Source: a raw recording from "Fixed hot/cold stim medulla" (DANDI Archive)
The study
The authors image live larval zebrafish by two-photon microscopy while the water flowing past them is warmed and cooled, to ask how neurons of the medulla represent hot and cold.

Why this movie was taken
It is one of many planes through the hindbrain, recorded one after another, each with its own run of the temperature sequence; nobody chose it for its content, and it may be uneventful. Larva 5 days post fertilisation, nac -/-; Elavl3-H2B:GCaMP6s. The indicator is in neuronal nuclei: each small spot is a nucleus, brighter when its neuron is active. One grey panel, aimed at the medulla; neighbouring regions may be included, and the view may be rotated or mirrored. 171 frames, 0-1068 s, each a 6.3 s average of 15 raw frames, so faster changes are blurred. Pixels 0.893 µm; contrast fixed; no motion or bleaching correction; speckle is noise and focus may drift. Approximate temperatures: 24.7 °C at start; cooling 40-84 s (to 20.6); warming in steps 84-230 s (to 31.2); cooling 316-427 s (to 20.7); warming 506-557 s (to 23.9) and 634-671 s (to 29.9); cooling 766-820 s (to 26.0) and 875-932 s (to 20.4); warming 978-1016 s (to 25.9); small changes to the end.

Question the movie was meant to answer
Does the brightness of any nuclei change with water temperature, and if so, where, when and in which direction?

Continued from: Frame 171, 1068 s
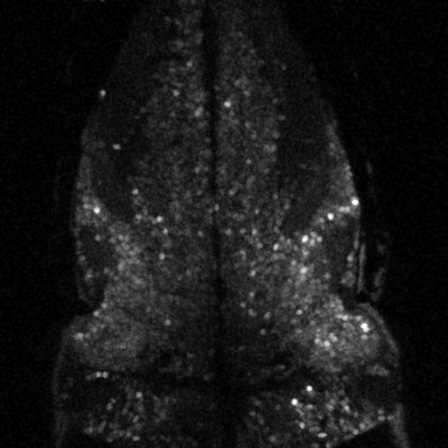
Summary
The larval medulla combines sensory input with motor and arousal drive. In other work, trigeminal and other somatosensory neurons carry skin temperature into the hindbrain. Here, caudal medullary neurons on both sides became collectively active during all four major coolings: from about 50-57 s (peak near 82 s), 358-402 s, within 6 s of cooling at 766 s, and by 905 s. Activity then continued in repeated bursts through the two long cold plateaus (to 515 and 986 s), and faded during warming from cold (88-119, 515-553 and 980-999 s). Bursts near 302-314 s, in hot water, and at 616 s show that cold is not their only drive.

Presumed tectal and cerebellar neurons followed the cold more smoothly. They brightened in the three deep coolings, stayed high while the water was near 20 °C and dimmed on warming. A smaller lateral rostral medullary group did the opposite. Some members were bright from about 107-113 s and more joined above 28 °C (207-245 s); most faded by 346-358 s, returned on the second warming, faded again between 779 and 836 s, and partly recovered from 1011 s. Nuclear calcium clears with a time constant near 4 s in other work [PMC8154985], so these plateaus mean continued drive.

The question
Yes for populations, with less certainty for single nuclei. Presumed tectal and cerebellar nuclei brighten with cold (regional signal against temperature, correlation about -0.8), and caudal medullary nuclei do so more weakly and in bursts. Lateral rostral medullary nuclei along the medial border of the neuropil brighten with warmth (about +0.7 to +0.8). Across all detected nuclei, about 19% follow temperature inversely and 4% directly with a correlation beyond 0.6, against about 1% in total when the temperature record is shifted in time. The 792 s caudal activity, in water near 28 °C, argues against a fixed cold threshold. A neighbouring plane of the same larva shows the same caudal, tectal and cerebellar rises in the deep coolings, and two other larvae also contain nuclei that follow temperature in each direction.

The main caution is that the focal plane itself moves with the water: it drifts toward one neighbouring plane in cooling and back in warming, most strongly at 345-465 s. That can mimic opposite warm and cold populations in single nuclei. It is too small in the first and fourth coolings to explain the equally strong tectal rises there. Behaviour was not recorded, so sensory drive cannot be separated from arousal or swimming.

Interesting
1. Cooling may raise the probability of caudal bursts rather than set firing directly. Latency varied from under 7 to over 40 s, and bursts recurred in steady cold (459, 949, 974 s); confidence is moderate. Freely swimming larvae in steady cold water swim less, with longer pauses and shorter bouts [PMC8456632], so more swimming is not an obvious cause. Repeated identical ramps with tail recording, then paralysis with fictive-swim recording, would separate sensory from motor drive.

2. Lateral-rim nuclei are often bright with the caudal medulla (377, 792, 949 s) and dim when it is quiet. A small depth change could contribute, but steadily dim nuclei barely change pattern in these steps, so the rim neurons may share the same drive. Confidence is low to moderate. Fast volumetric imaging with a second, calcium-independent nuclear label would distinguish these.

3. Cerebellar-lobe neurons seem suppressed by warmth as much as driven by cooling: they are bright near 24-25 °C (559-584, 854-886 s) and near 20 °C, but dim above about 27 °C. In cold they also tend to dip when the caudal medulla bursts (402, 949, 986 s). Confidence is moderate for the first and low for the second. Slow temperature steps with registered imaging and recorded behaviour, across larvae, would test both.

